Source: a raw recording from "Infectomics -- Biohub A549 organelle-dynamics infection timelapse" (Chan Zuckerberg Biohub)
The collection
Live A549 human lung adenocarcinoma cells carrying fluorescent reporters are filmed on Mantis, a combined label-free and light-sheet microscope, to follow organelles over time with and without virus. With this marker there are 45 dengue fields (five wells) and 9 uninfected control fields (one well). Fields of one well can overlap, so they are not independent replicates.
What is filmed: cells given dengue virus at MOI 5. Left panel, fluorescence: green is TOMM20 (mitochondria); magenta is pAL40, a viral infection reporter. The record does not describe its design; from general knowledge, flavivirus sensors of this kind are anchored in the endoplasmic reticulum and move into the nucleus once cut by the viral protease. Right panel: label-free phase of the same field, one plane. There are 67 frames, 30 min apart, from 4 to 37 h after infection (taking the archive's 'hours post perturbation' as the first frame); 0.227 µm per pixel. Fluorescence is a projection that may not span the cells' whole depth, shown at gamma 0.7 with fixed contrast; the brightest parts can saturate. Bleaching, drift and focus are uncorrected. The field was not chosen for its content and may be uneventful.

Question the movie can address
What, if anything, happens to the reporter, the mitochondria and the cells over this period, and when?

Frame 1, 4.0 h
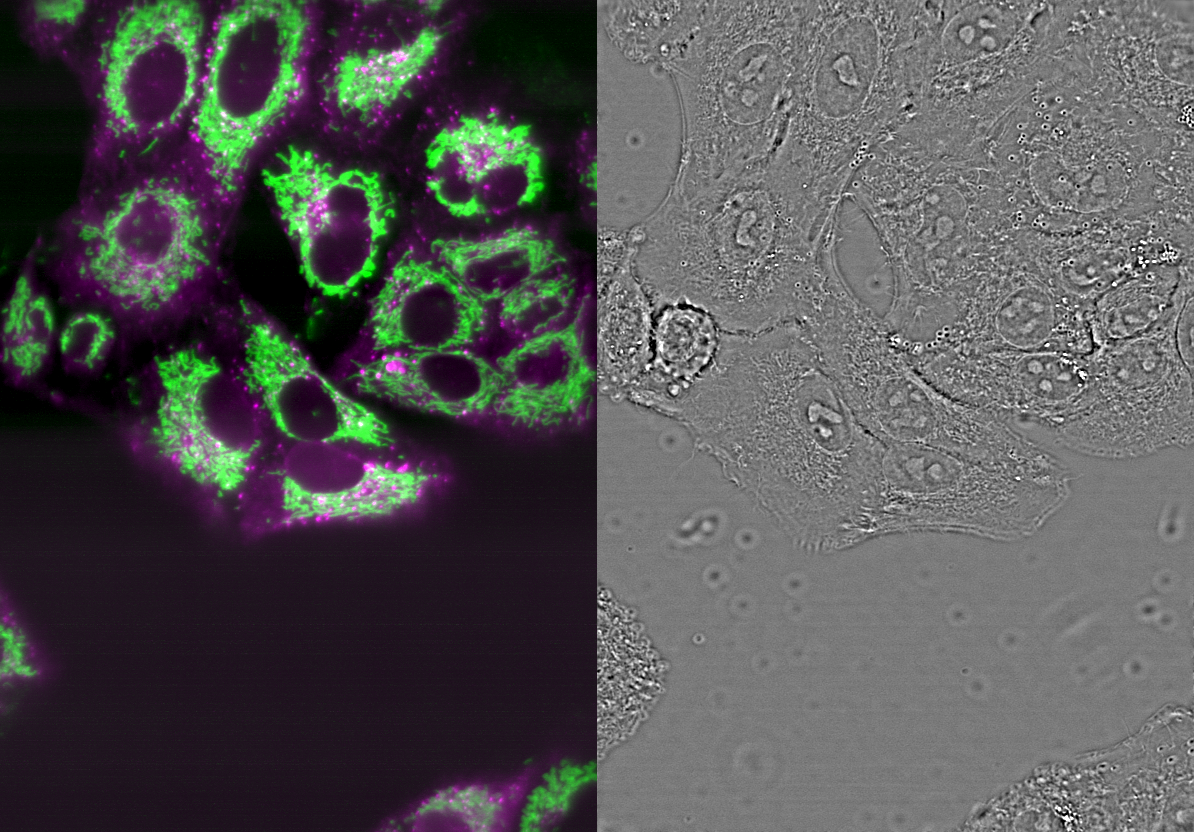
These A549 cells form a flat epithelial island, with edge cells spreading lamellae onto bare substrate. TOMM20, part of the import complex in the mitochondrial outer membrane, outlines the mitochondria that supply ATP and also serve as a platform for antiviral MAVS signalling. Dengue enters by endocytosis, and its RNA is translated and copied on ER membranes. Its NS2B-NS3 protease cuts the viral polyprotein and, if pAL40 follows the usual design, would also free the reporter to enter the nucleus. The movie can therefore ask when protease activity appears in each cell, and whether mitochondria or survival change with it.

At 4 h, infection has probably not got beyond entry and early translation. Most nuclei exclude the reporter, which lies as a faint cytoplasmic haze with puncta near the nucleus, perhaps in endosomes, lysosomes or aggregates. One cell at the free edge has a mildly brighter nucleus; this could be baseline leakage or out-of-focus signal, so it is worth following. Mitochondria form dense tubular networks around nuclei, thicker and brighter in a few cells, which may simply express more TOMM20. Nucleoli are prominent and cells well spread, apart from one rounded cell at the island's margin, which may be dividing, loosely attached or dying.

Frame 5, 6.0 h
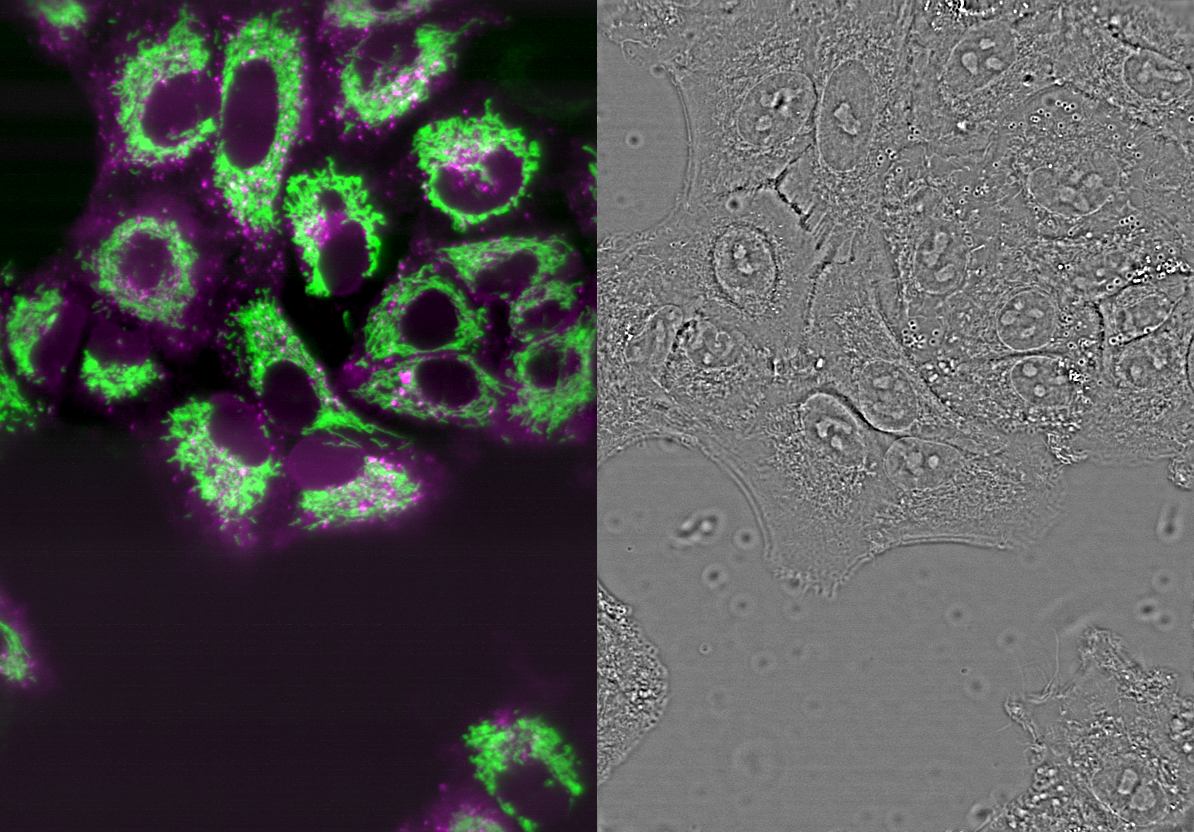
The epithelial island is still behaving like healthy, motile tissue, with no clear sign of a viral effect yet. The rounded cell at the margin flattened within about half an hour, and by 5 to 6 h it and its neighbour are spread side by side, each with a distinct nucleus and its mitochondria massed to one side. That fits two daughters re-adhering after mitosis and argues against the earlier possibility that the cell was dying, although the division itself was not seen.

Nearby cells have closed the slit-like gap inside the island by about 5 h, probably by extending lamellae. An edge cell throws out a transient ruffle at 5 h and then a broader lamella, while another cell migrates in from below.

Most nuclei still exclude pAL40. The edge cell's nucleus stays mildly bright, and its neighbour's is perhaps slightly brighter than before, too little to call protease cleavage. TOMM20 still outlines tubular mitochondria that shift with the nuclei, without obvious fragmentation.

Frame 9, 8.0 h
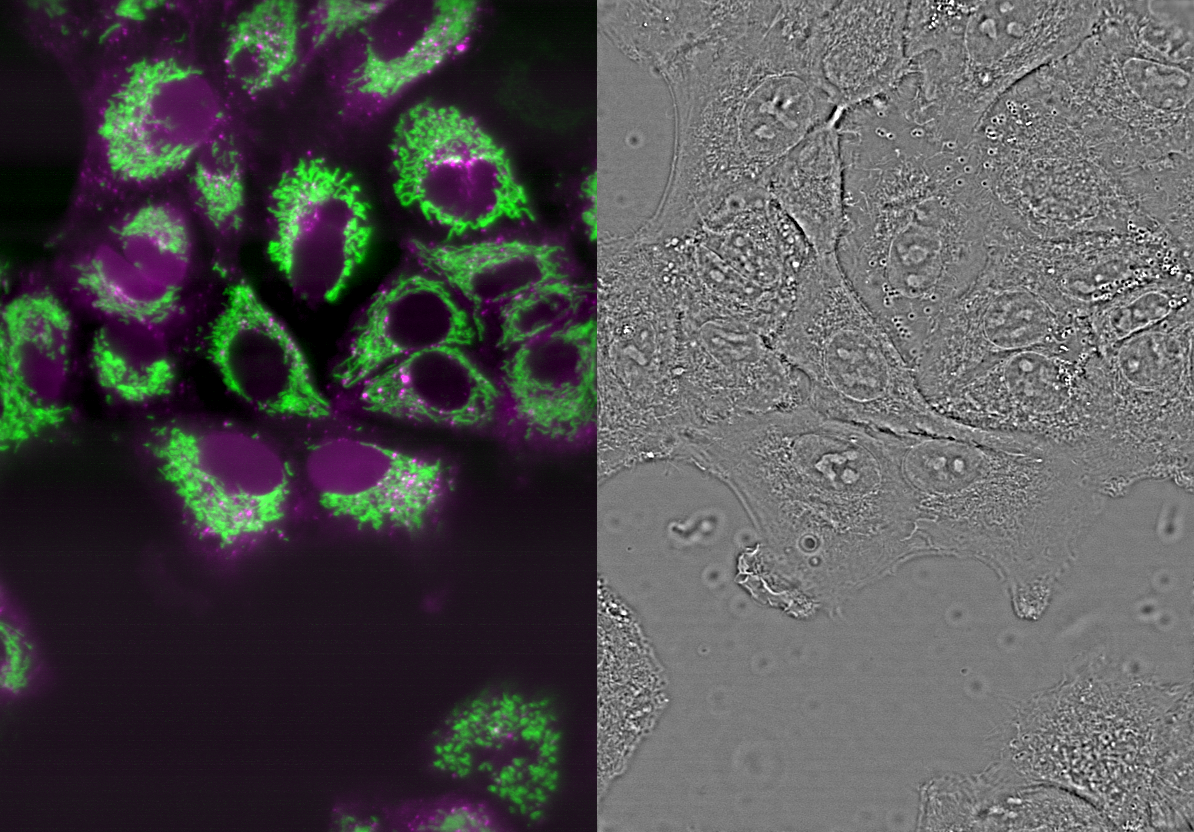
The reporter is now entering a subset of nuclei. The two neighbouring edge cells, only faintly bright before, have a smooth, progressively stronger pAL40 signal across their nuclei by 8 h, and the nucleus of an upper-left cell rises too, while the triangular cell just above the edge pair stays dark. This cell-to-cell difference and steady rise suit early protease cleavage. Nuclei in two uninfected fields of the same experiment show no such filling, which argues against simple leakage, and a comparable dengue reporter also begins to translocate at about 8 h (PMC9640912).

The island still divides. One cell rounds up by 7 h, held by radial retraction fibres, and by 7.5 h there are two daughters with separate mitochondrial masses. At 8 h their flattening nuclei carry pAL40 that the parent's largely lacked, so cut reporter is probably being imported as the envelopes re-form.

The elongated cell above contracts into a compact body with long processes at 7.5 h and has divided by 8 h: its mitochondria lie in two separate bodies joined by a thin bridge. TOMM20 still shows tubular networks in the cells with brighter nuclei, so reporter entry comes without visible mitochondrial collapse.

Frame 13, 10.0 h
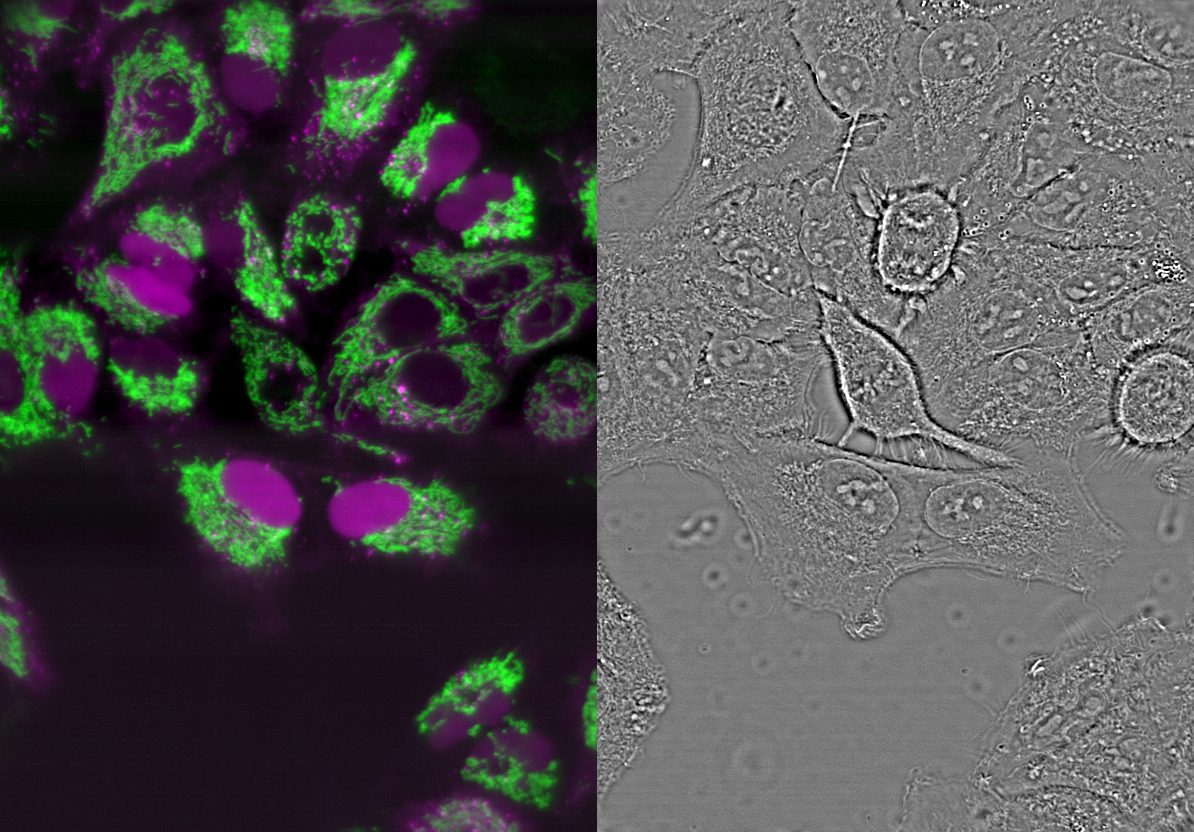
Division now dominates the island while pAL40 goes on accumulating in nuclei. A cell in the upper right cleaves at 8.5 h, and its re-spreading daughters acquire smooth nuclear pAL40 that reaches about one and a half times the mother's level by 10 h. A second cell, beyond the island, also divides at 8.5 h, but its daughters' nuclei stay much fainter. So division alone does not set the signal; each pair probably inherits whatever free reporter its mother held and then imports more as cleavage continues.

The edge pair's nuclei keep brightening without dividing, one of them more than doubling between 8 and 10 h, whereas several neighbouring interphase nuclei remain dark. The upper-left cell loses its nuclear pAL40 between 9.5 and 10 h as mitochondria spread over its centre, probably because its nuclear envelope has broken down and released the reporter.

At 10 h the central cell, whose nucleus had already begun to gain reporter, and one at the right have rounded up on retraction fibres, and the triangular cell has contracted, probably also entering mitosis. Their mitochondria become shorter and scattered, as expected in mitosis, so this is not evidence of viral damage.

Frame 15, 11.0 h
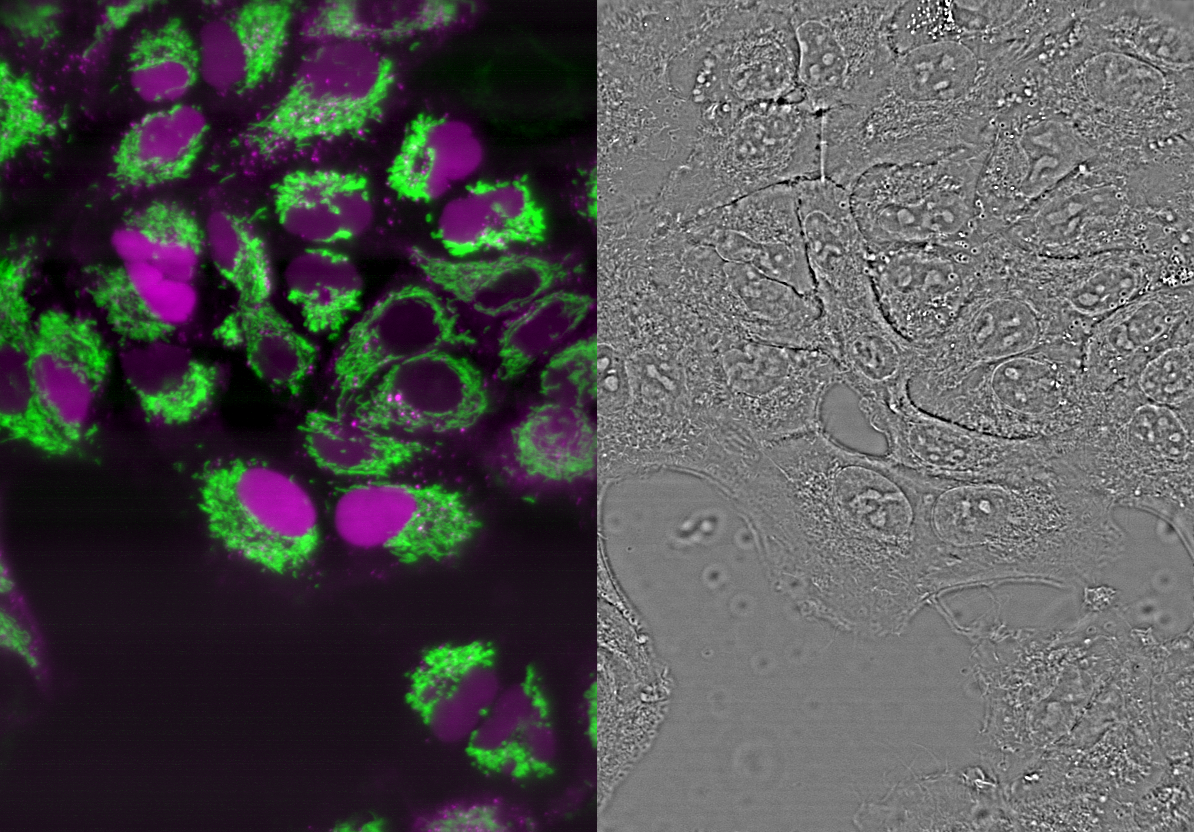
The three cells suspected of entering mitosis have now divided. The central cell and the triangular one each split into two by 10.5 h, the triangular cell's daughters drawing apart along its long axis. The upper-left cell rounds on retraction fibres at 10.5 h and is two spreading daughters by 11 h, supporting envelope breakdown as the reason its nucleus lost pAL40. The rounded cell at the right has flattened too, apparently as two.

All six daughters of the first three cells show diffuse nuclear pAL40 by 11 h, though far less than the edge pair. The central and upper-left mothers already carried some in their nuclei. The triangular cell's nucleus had looked dark, so its daughters' modest gain is new. Mitosis by itself is a poor explanation: when uninfected cells of this experiment divide, both daughters' nuclei stay as dark as the mother's. Reporter freed by early protease activity is more probable, with envelope re-formation redistributing it. The edge pair, which have not divided, are much brighter, as continued cleavage and import would predict.

Mitochondria cap the daughters' nuclei and remain tubular, so inheritance looks normal. Edge lamellae now reach the cells across the gap.

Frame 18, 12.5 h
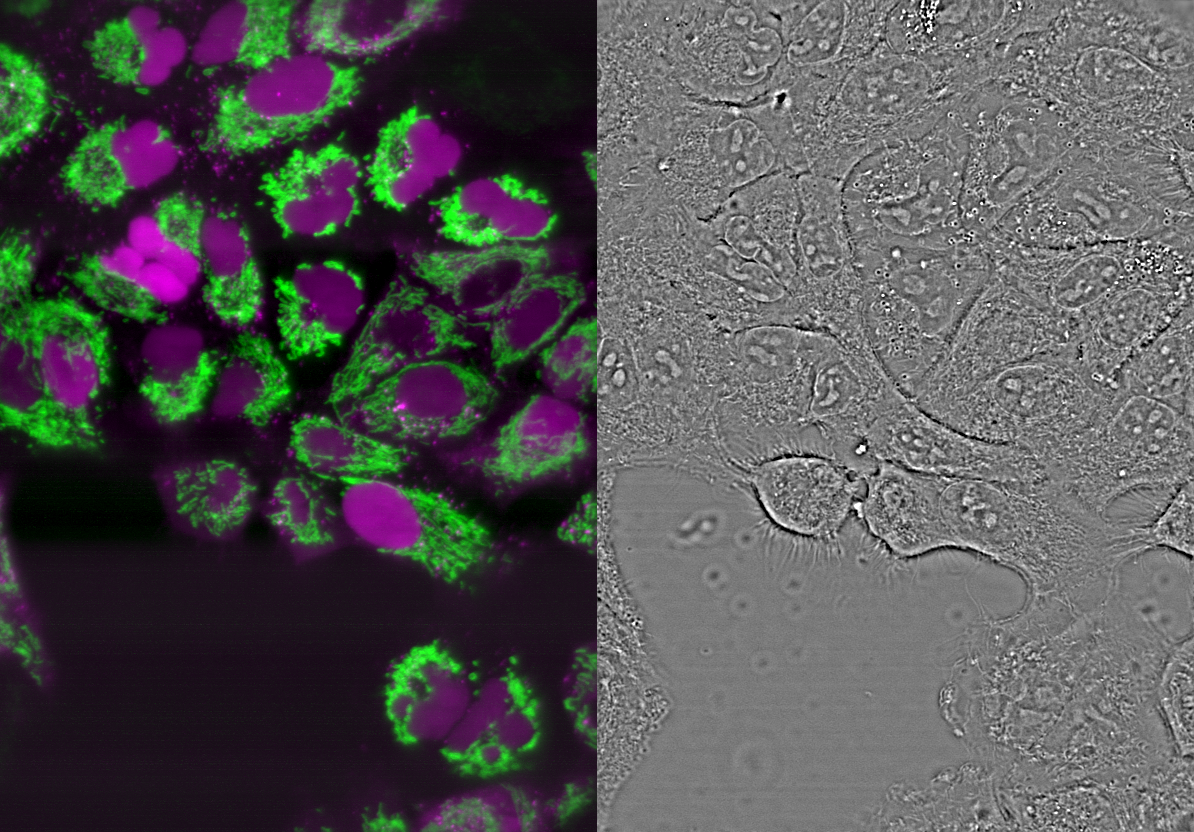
One of the two bright edge cells enters mitosis, showing that strong nuclear pAL40 does not stop the cell cycle. At 11.5 h its nucleus is intact and full of reporter. By 12 h the nucleus has gone in phase and a dim pAL40 haze fills the cell, as expected if envelope breakdown releases soluble reporter. By 12.5 h two daughters are rounded on retraction fibres, with only faint central signal, while their undivided neighbour stays bright. If earlier divisions are a guide, reporter should re-enter as their nuclei expand.

Other nuclei gain reporter with no division at all. In the lower of two central-right cells, a faint nucleus at 11 h more than doubles its pAL40 by 12.5 h, while the upper stays darker. With uninfected nuclei staying dark throughout, this is best explained by protease release starting at different times in different cells.

Several earlier daughters have lobed nuclei, perhaps from post-mitotic reshaping. Mitochondria remain tubular in interphase cells, so reporter entry still comes without collapse.

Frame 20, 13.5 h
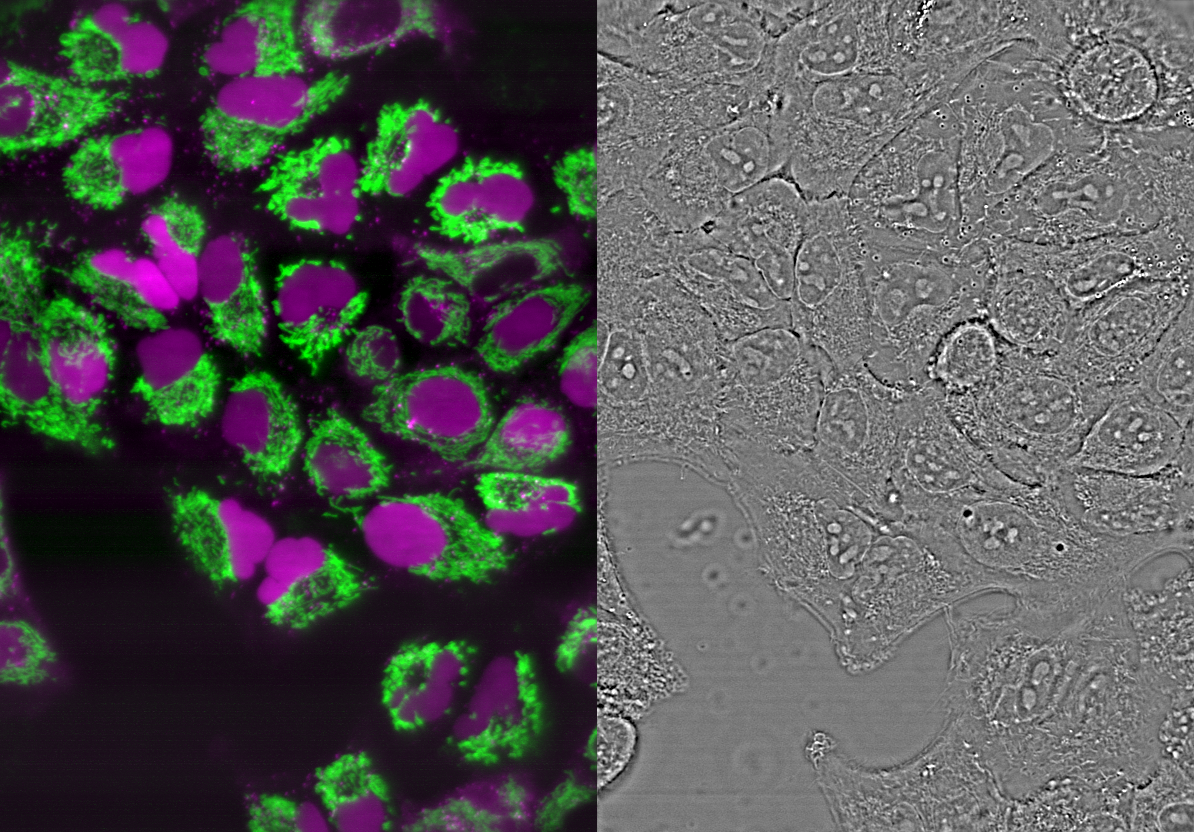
The edge daughters confirm that released reporter returns to the nucleus quickly. Barely marked at 12.5 h, both have flattened by 13 h with nuclei full of pAL40, at least as bright as their undivided neighbour's. Refilling within about half an hour suggests soluble, import-competent reporter was inherited from the bright mother, in keeping with prior cleavage but not proving it.

The upper central-right cell offers a useful contrast. It rounds up by 13 h, its mitochondria scattered as separate filaments, and by 13.5 h has become two small daughters with dim nuclei. They are only just re-forming, so low signal may reflect timing as much as little free reporter. The undivided cell below them keeps gaining nuclear pAL40, as does a neighbour to the right, while the elongated cell above still excludes it. Entry therefore remains asynchronous and partly independent of mitosis.

Another cell, in the upper right, rounds by 13.5 h, probably for division. TOMM20 shows intact networks in interphase cells, and the edge daughters advance a broad lamella into the gap.

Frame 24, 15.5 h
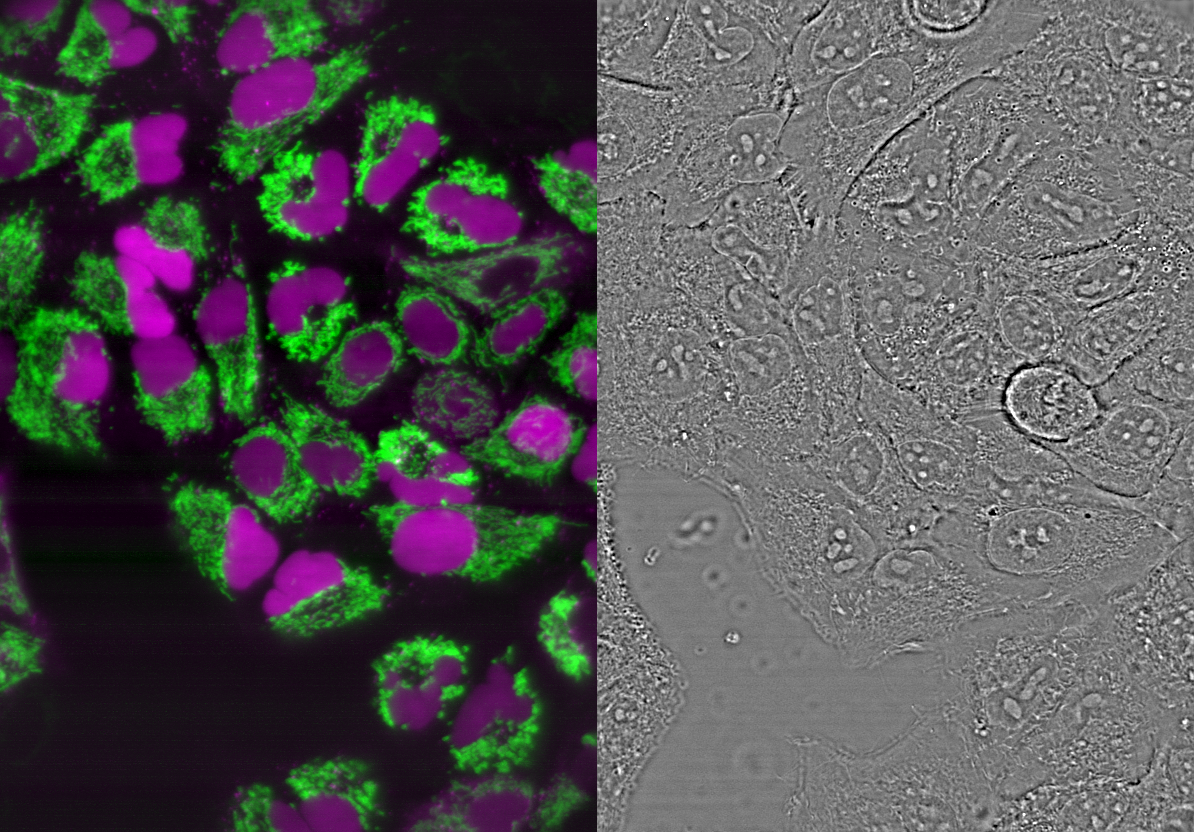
The dim nuclei of the new central-right daughters were mostly a matter of timing. Both cells flatten by 14 to 14.5 h, and their expanding nuclei fill with smooth pAL40, but they level off well below the edge daughters. They probably inherited less free reporter, through lower expression or less cleavage.

The undivided cell below them keeps its strong nuclear reporter through 15 h, then enters mitosis. By 15.5 h it is round with condensed chromosomes visible in phase, its nucleus has emptied into a faint cell-wide haze, and its mitochondria form loose concentric filaments. Its right-hand neighbour gains nuclear pAL40 without dividing, while the elongated cell still excludes it.

The rounded upper-right cell re-spreads by 14.5 h, apparently as two daughters, but carries almost no TOMM20 or pAL40. Its darkness therefore says nothing about infection.

In several cells the nucleus stays notched around a mitochondria-poor pocket, perhaps the centrosome and Golgi or remodelled ER. Mitochondria remain tubular or thickly clustered, and lamellae narrow the gap, so the island still looks viable.

